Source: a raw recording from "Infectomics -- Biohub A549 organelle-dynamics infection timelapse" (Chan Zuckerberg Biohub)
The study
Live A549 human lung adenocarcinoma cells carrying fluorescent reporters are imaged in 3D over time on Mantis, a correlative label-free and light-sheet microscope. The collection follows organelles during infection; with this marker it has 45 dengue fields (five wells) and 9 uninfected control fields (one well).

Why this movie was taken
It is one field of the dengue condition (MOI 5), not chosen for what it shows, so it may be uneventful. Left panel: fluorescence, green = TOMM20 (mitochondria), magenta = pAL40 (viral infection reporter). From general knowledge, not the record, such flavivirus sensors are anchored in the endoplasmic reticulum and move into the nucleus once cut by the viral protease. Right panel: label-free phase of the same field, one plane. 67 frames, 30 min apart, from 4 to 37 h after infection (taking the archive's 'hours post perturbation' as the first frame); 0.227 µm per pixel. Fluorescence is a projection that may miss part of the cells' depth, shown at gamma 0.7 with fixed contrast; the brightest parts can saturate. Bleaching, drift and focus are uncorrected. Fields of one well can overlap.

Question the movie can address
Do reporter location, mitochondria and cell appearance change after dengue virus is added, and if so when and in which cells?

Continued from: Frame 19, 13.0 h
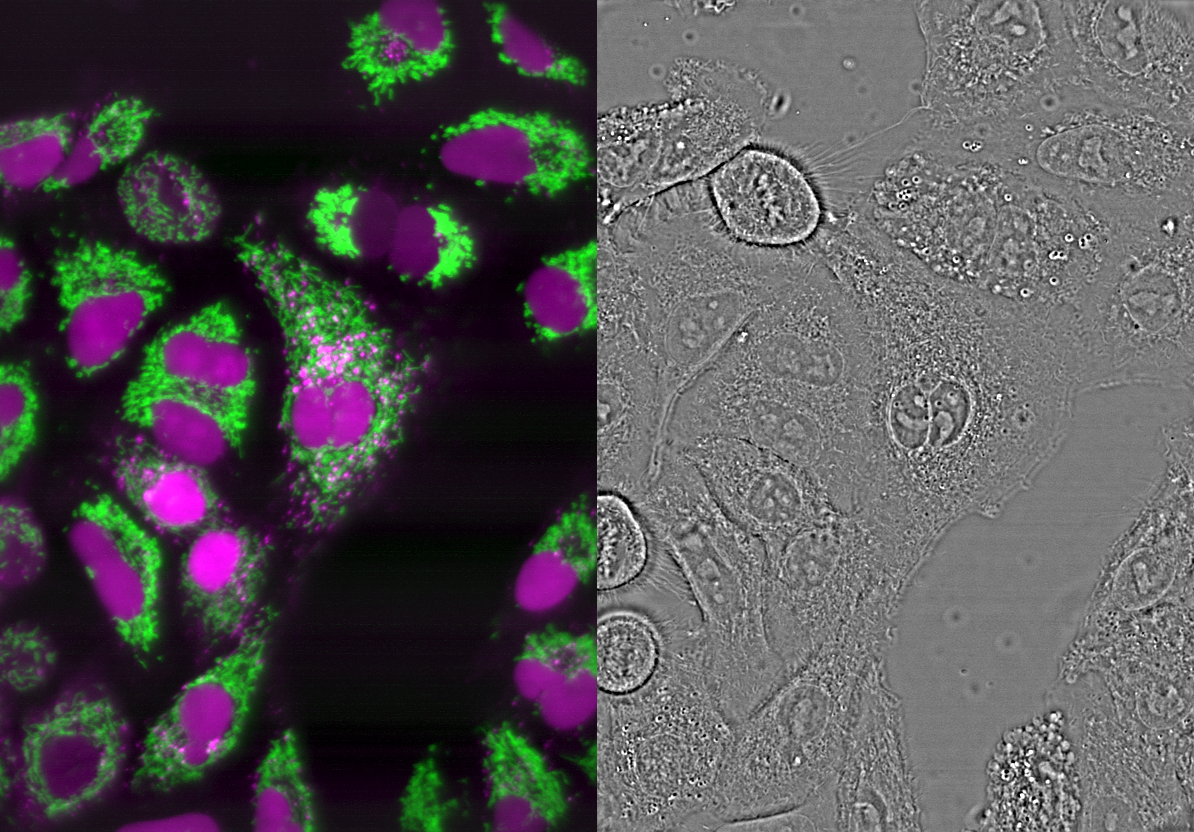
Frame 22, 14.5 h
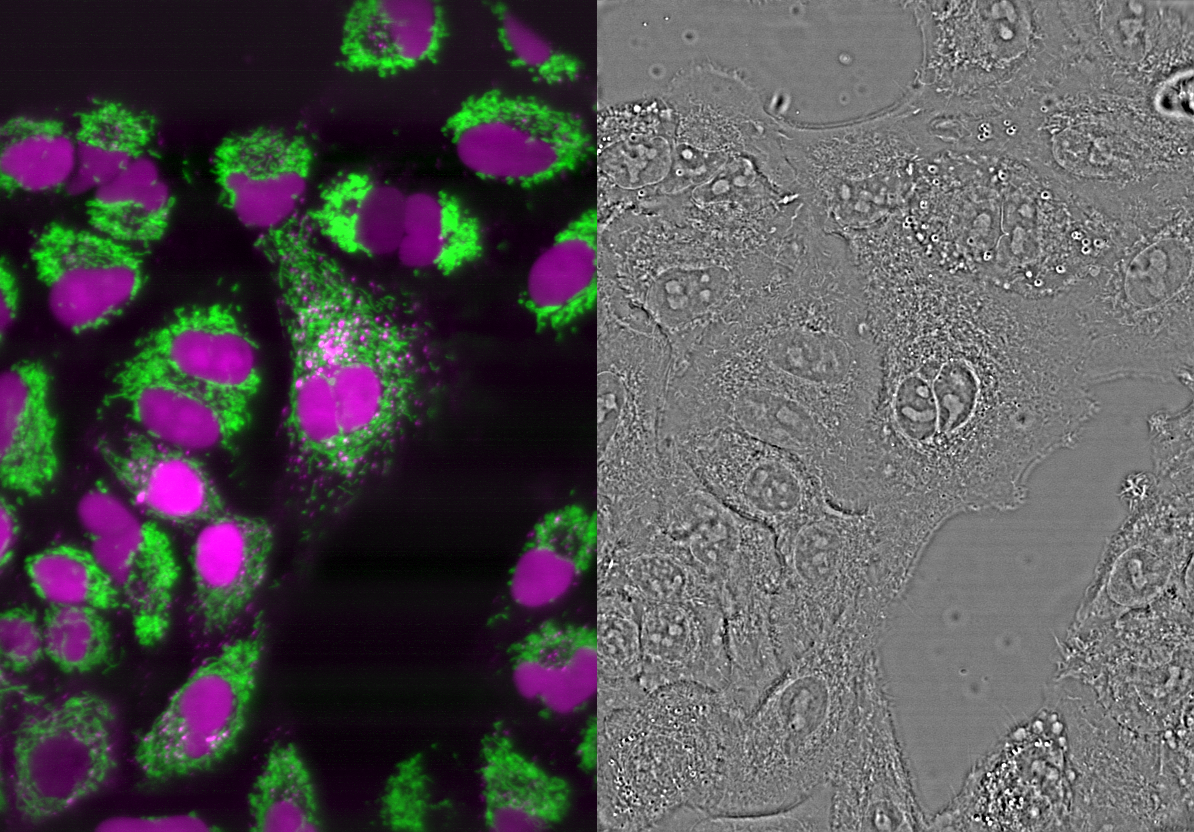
All three dividing cells reach telophase or later within 30 minutes, and their daughters re-form reporter-filled nuclei almost at once. The large-nucleolus cell yields two separated daughters by 13.5 h. In the lower-left island one rounded cell has clearly become two, while the other's second daughter is mostly out of view. These nuclei already hold reporter at 13.5 h and exceed their cytoplasm by 14.5 h, whereas the first division's nuclei were still dim at 5.5 h. Much of the reporter is therefore probably now soluble and readily re-imported. The large-nucleolus mother kept a dim nucleus, so division may have helped its daughters fill; division alone is not enough, because daughters in the uninfected fields keep dark nuclei.

Meanwhile the daughters flatten and gather mitochondria into rings or caps, as after earlier divisions. The binucleate cell's nuclei brighten slightly while its juxtanuclear puncta remain, and the first division's patch is nearly gone. The granular cell's nucleus stays dim. Interphase networks show no shared remodelling, and the vacuolated cell still persists.

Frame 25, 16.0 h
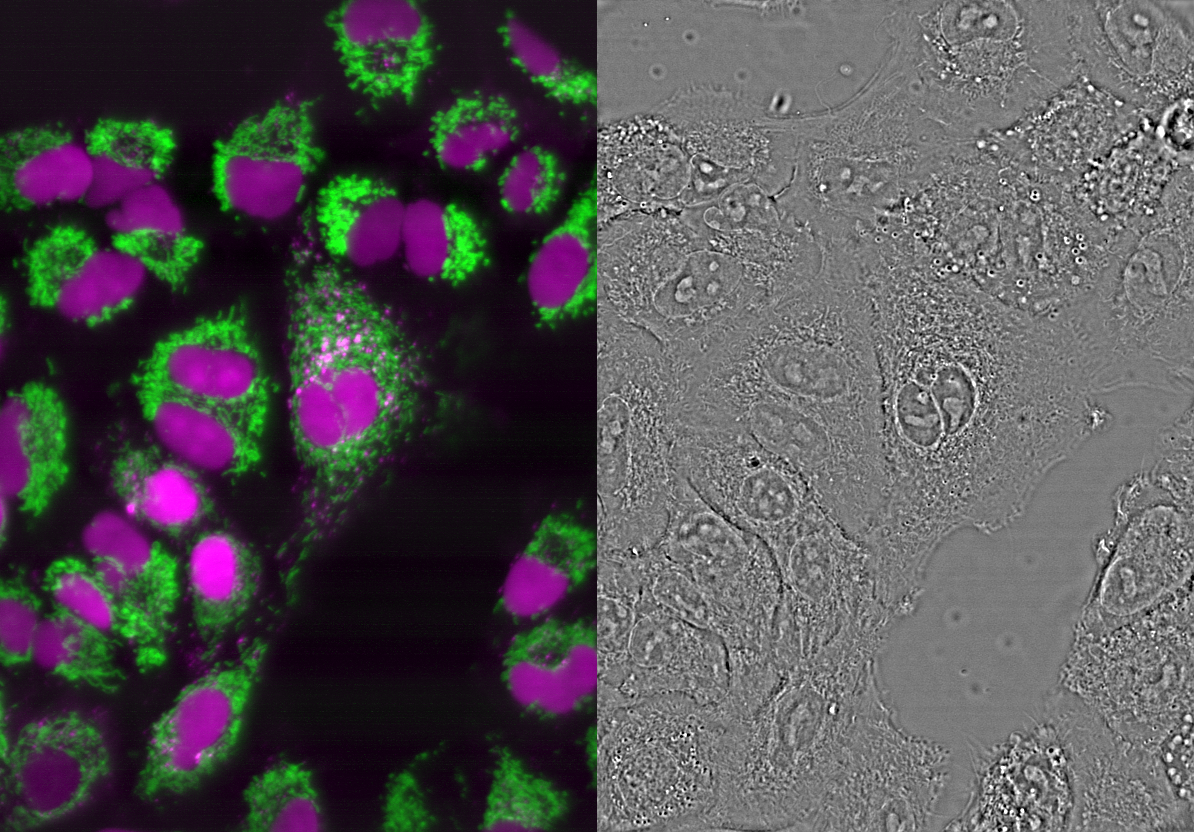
A cell at the upper right of the field now shows where the nuclear reporter goes during mitosis. At 14.5 h its nucleus is filled. By 15.0 h the nuclear region has dimmed below its surroundings, the outline is lost in phase, and faint reporter extends into the cytoplasm and thin margins while the cell is still spread. Nuclear envelope breakdown probably let a soluble pool escape before rounding, directly supporting the reading at 13.0 h. The cell is round with retraction fibres and short, scattered mitochondria at 15.5 h. By 16.0 h its two daughters have small nuclei already brighter than their cytoplasm, so re-import is again rapid. This shows that the reporter is mobile, not which protease freed it.

The third division's daughter nuclei brighten gradually, while the binucleate cell keeps its puncta and the granular cell its dim nucleus. Interphase mitochondria still show no shared remodelling, and division continues despite reporter-filled nuclei.

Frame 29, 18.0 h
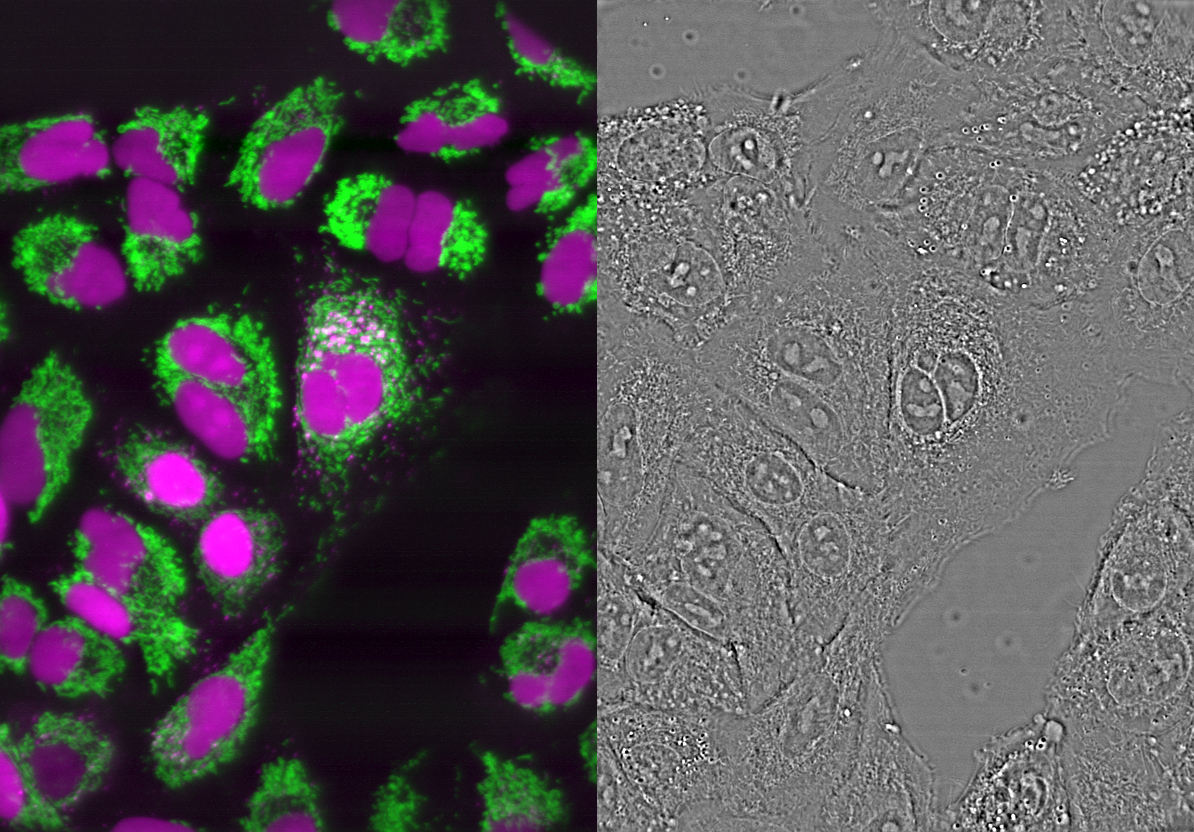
No cell enters mitosis in view over these two hours, and reporter location is close to a plateau: nearly every nucleus stays filled, while the granular cell's remains dim. The upper-right division's daughters respread, gathering mitochondria into caps while their nuclei enlarge and become elongated or lobed, still reporter-filled.

The clearest change is in the binucleate cell. Its long trail of mitochondria thins after 16.5 h, and by 18.0 h most lie packed around the two nuclei, still largely filamentous. The thin lamella beside it, probably its own, continues to advance into the open gap, so the cell is not simply rounding up. Microtubule-based transport toward the cell centre probably moves the organelles inward. Migration or repolarization could cause this as readily as infection, and no other cell clearly does the same. Its reporter puncta also draw together beside the nuclei and look brighter, more likely through crowding than new accumulation. This pool still resists release.

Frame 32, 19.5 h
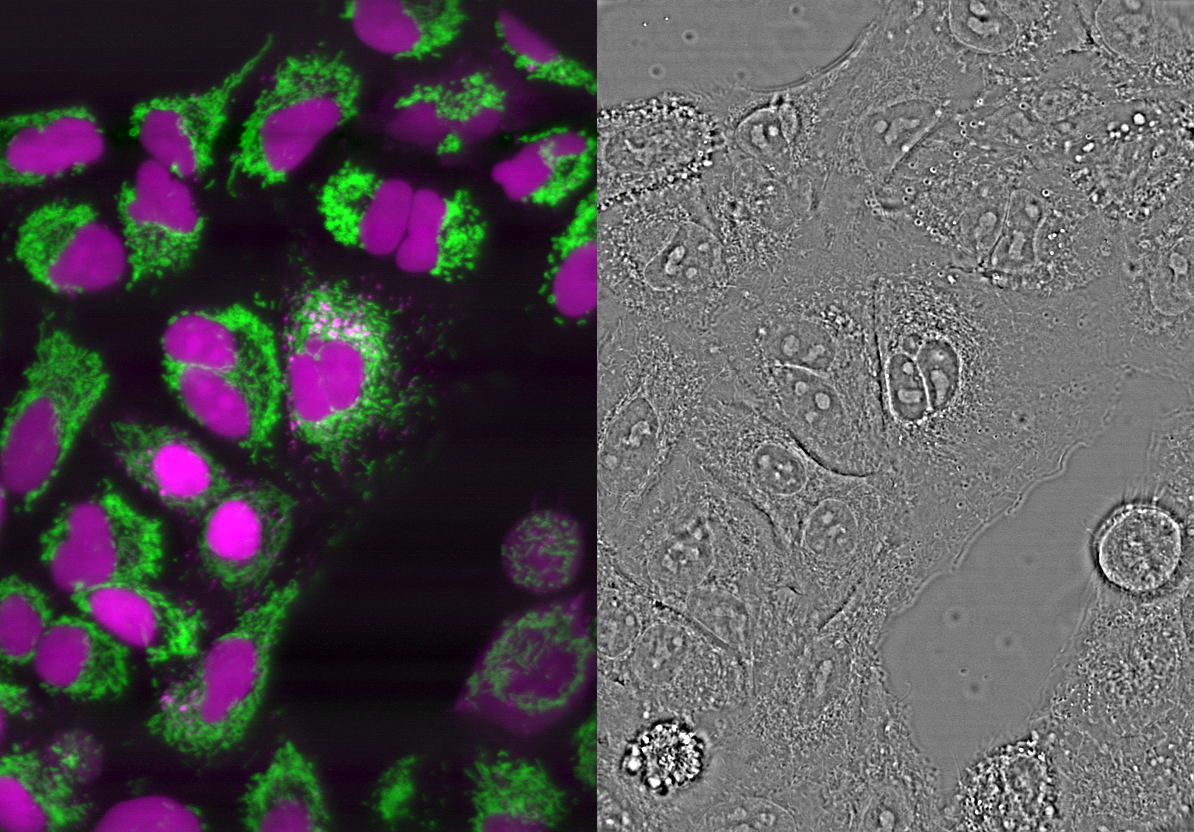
The granular cell with the dim nucleus is probably dying. Between 18.5 and 19.0 h it collapses into a compact, coarse mass of blebs and granules with faint, clumped mitochondria, and it stays that way at 19.5 h. The texture differs from the smooth mitotic cells here and suggests apoptosis-like collapse, without identifying the pathway or a viral cause. It never filled its nucleus strongly with reporter, so reporter release and death do not go together in this cell.

Across the gap, two neighbours enter mitosis between 19.0 and 19.5 h, ending the lull. One is already round, with retraction fibres and scattered short mitochondria. The other is still spread while reporter spills through its cytoplasm to its margins, again consistent with envelope breakdown freeing a soluble pool. In the upper right, one daughter of the 15–16 h division also loses nuclear reporter to its surroundings at 19.5 h. It divided only about 3.5 h earlier, stays spread, and has a strongly indented nucleus, so nuclear envelope rupture is likelier than another mitosis.

Other nuclei stay filled, and interphase mitochondria show no shared remodelling.

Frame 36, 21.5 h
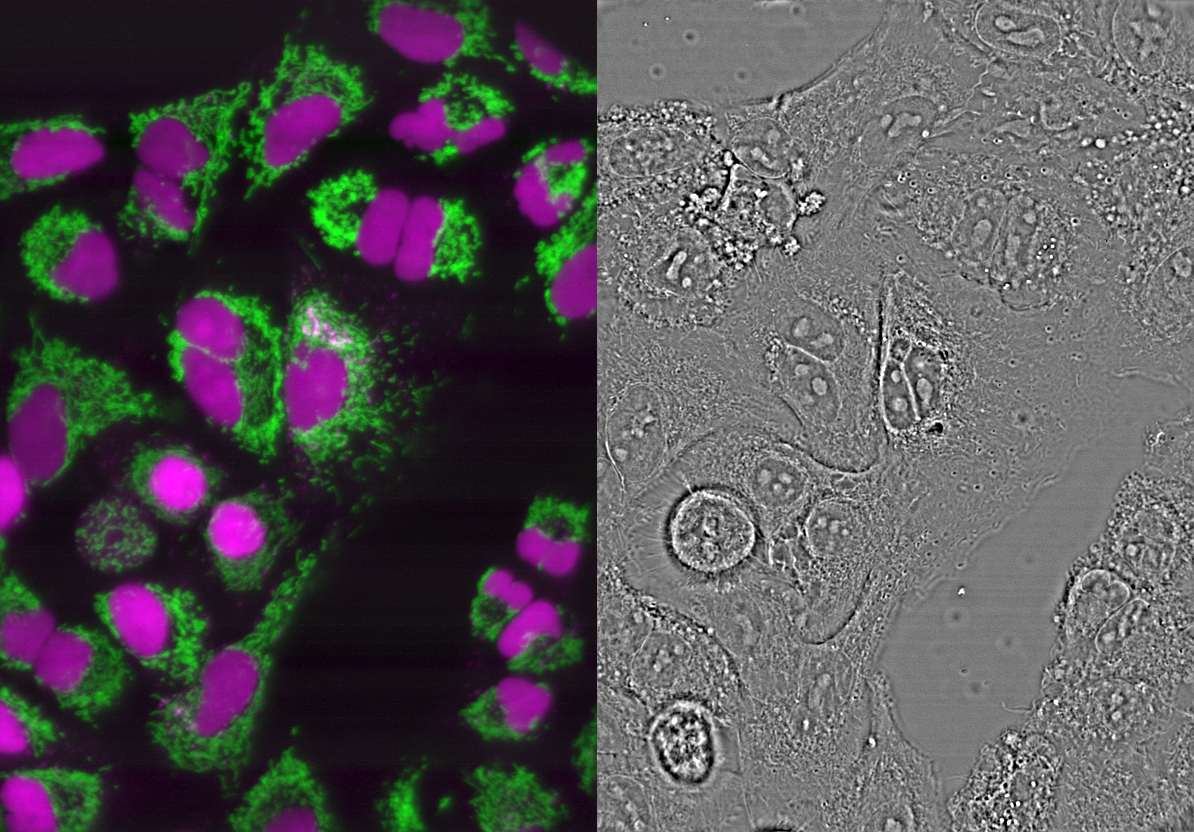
Both cells across the gap finish mitosis: the first has two daughters by 20.0 h and the second by 20.5 h. The four daughters refill their nuclei with reporter and gather mitochondria beside them as they flatten, so growth and re-import continue. A lower-left cell follows. Its mitochondrial cap becomes a ring, nuclear reporter dims by 21.0 h, and by 21.5 h the cell is round, consistent with envelope breakdown.

The upper-right cell regains nuclear reporter by 20.0 h without rounding or dividing. That supports transient nuclear envelope rupture with rapid repair and re-import.

By 21.5 h a cell in the upper-left island has abruptly extended clustered blebs, while its reporter-filled nucleus shrinks and its mitochondria thin out. It is probably beginning to die, though one frame cannot settle that or a viral cause. The granular cell stays compact and loses its remaining fluorescence, consistent with death, unless it has lifted beyond the projection. Other interphase mitochondria show no shared remodelling.

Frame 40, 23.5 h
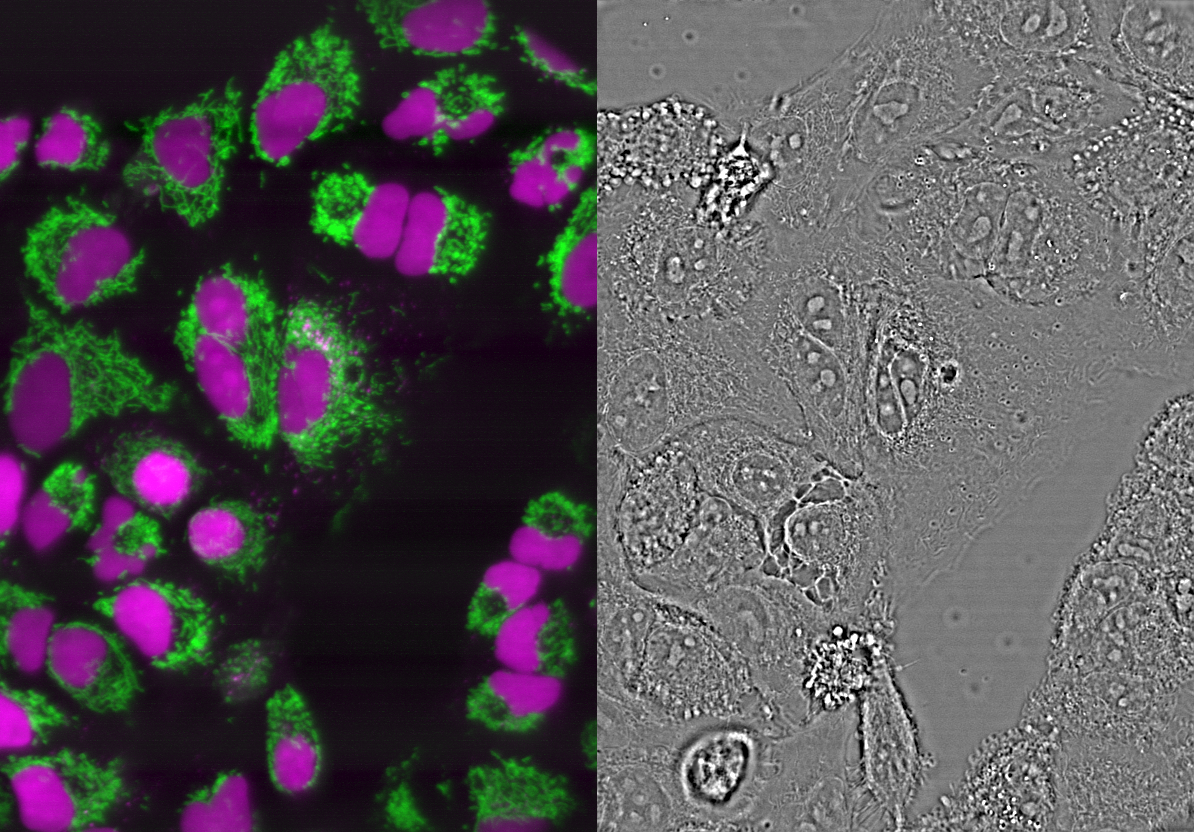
Cell death is becoming more frequent, and now includes cells with reporter-filled nuclei. The blebbing cell in the upper-left island shrinks to a compact mass by 22.0 h and its nuclear signal disappears, supporting the earlier reading that it was dying. A trailing cell in the lower island still has a filled nucleus and filamentous mitochondria at 22.5 h. By 23.0 h it is a blebbed clump with scattered, faint mitochondria and reporter, so its collapse is abrupt and probably apoptosis-like. Dengue could contribute, but dying cells alongside healthy reporter-filled neighbours do not establish that.

Division continues. The rounded lower-left cell yields two daughters by 22.0 h, and one rebuilds a lobed nucleus around its mitochondria. An upper-left edge cell rounds at 22.5 h as its nuclear reporter disperses, then leaves two refilled nuclei by 23.5 h. A bottom-edge cell also rounds; the narrow cell beside the dead clump is probably one daughter. Surviving interphase networks show no shared remodelling.

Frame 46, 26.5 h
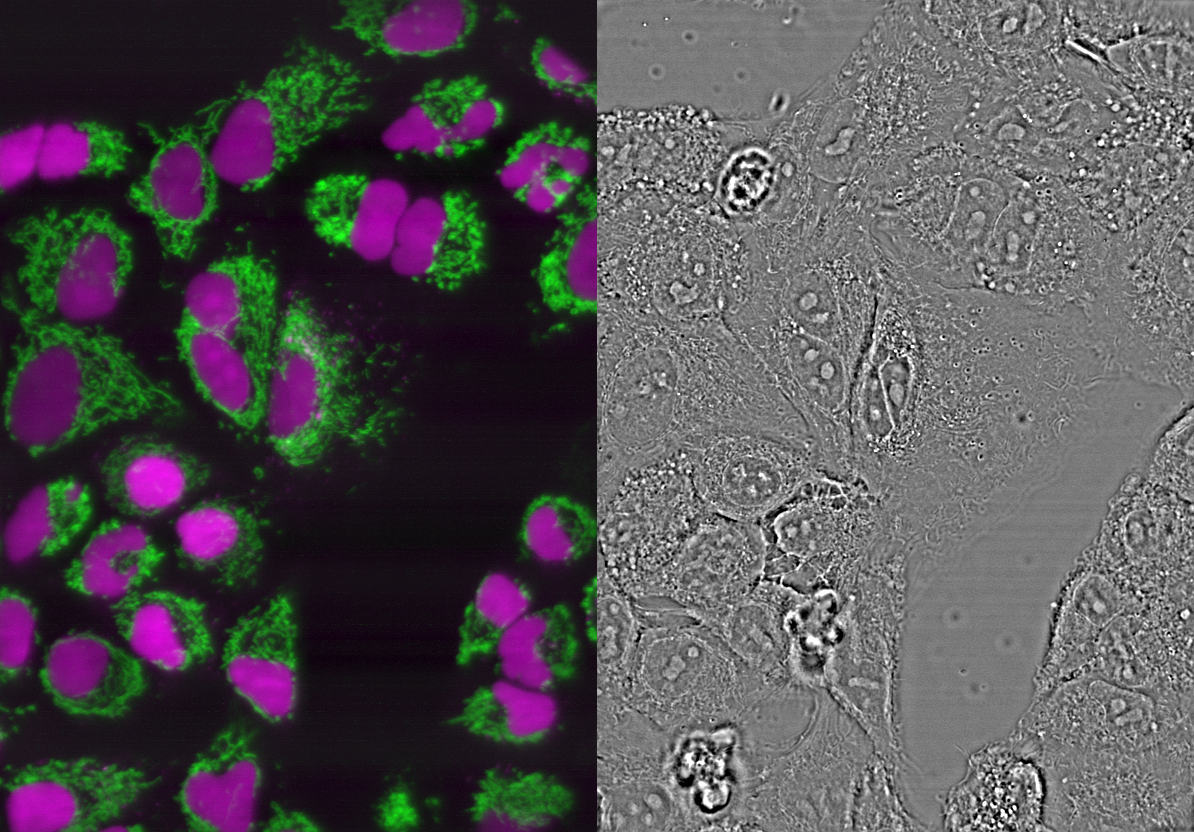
Over these three hours the cells mostly recover from earlier divisions, and earlier deaths run to completion. The narrow cell beside the lower-island clump stays elongated until 24.5 h, then broadens by 25.0 h as its nucleus widens and its mitochondria fan into a network on one side. It settled in while its neighbour broke down: that clump loses its remaining fluorescence by 25.0 h and condenses into a few large blebs. The granular dead cell also breaks into blebs by 25.0 h, probably late apoptotic fragmentation or secondary necrosis. No clear new collapse of a reporter-filled cell appears, so the cluster of deaths has not accelerated.

In the upper island, one cell's nucleus shifts toward its neighbour, leaving its filamentous mitochondria spread behind it, probably through migration or repolarization. A cell at the upper-right corner rounds around 25.0 h and its nuclear reporter dims; a filled nucleus is there by 26.5 h, suggesting mitosis partly out of view.

Nuclear reporter otherwise holds its plateau, without shared mitochondrial remodelling.

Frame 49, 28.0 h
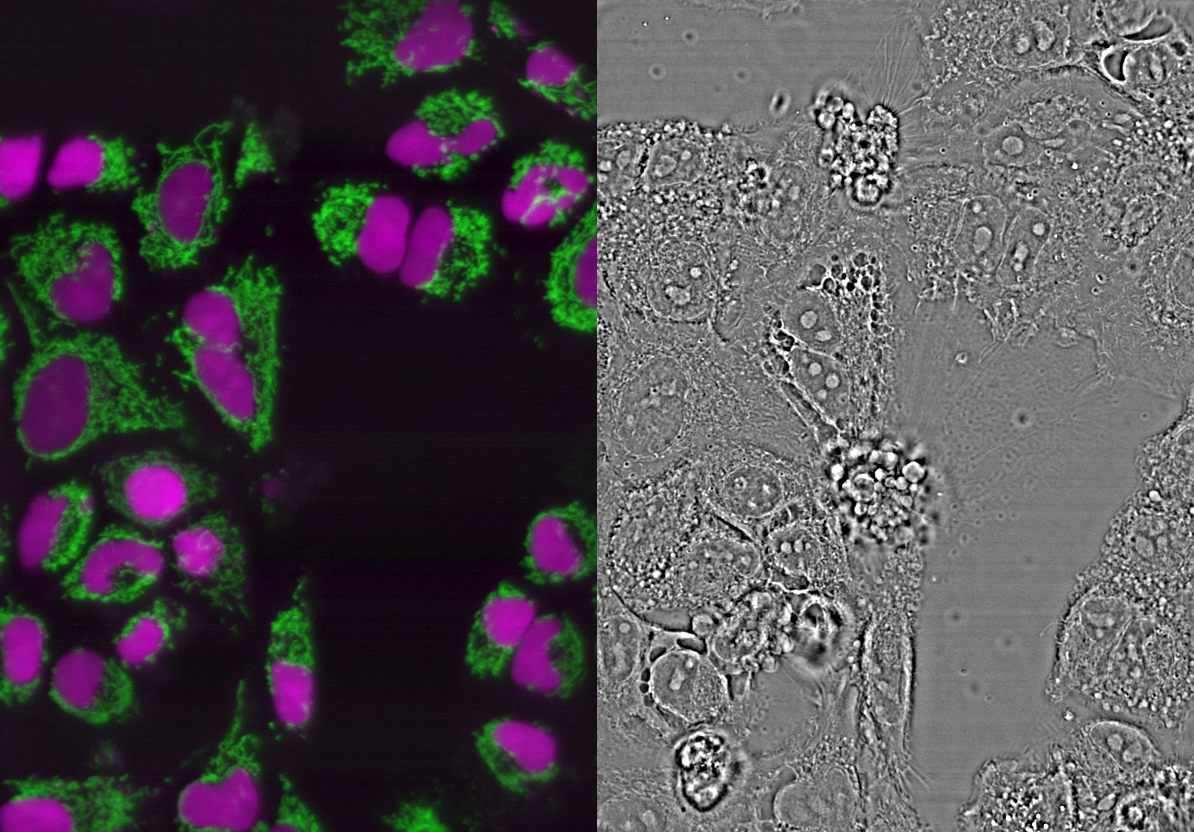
Cell death now speeds up. Between 27.5 and 28.0 h two cells with reporter-filled nuclei collapse into clustered blebs: the puncta-bearing binucleate cell, and the upper-island cell whose nucleus had shifted toward its neighbour. Both still had filamentous mitochondria at 27.5 h, so any commitment to die left no obvious mark on the network. The first loses its broad lamella and nearly all fluorescence; the second keeps a faint mitochondrial remnant. Apoptosis-like collapse with protein leakage is likely, though lifting beyond the projection could add to the loss. The puncta, though thinning, could still be made out shortly before collapse.

A lower-island cell also starts blebbing as its nucleus and mitochondria shrink, so it is probably dying. The probably binucleate cell left by the second division, beside the lost cell, gains vesicles along retracted margins around both nuclei together, reflecting stress or lost contact. Dengue infection is the likelier driver of this cluster: uninfected fields, imaged on the same schedule, show only scattered small debris at this age, so light alone does not explain it. Surviving networks remain filamentous.

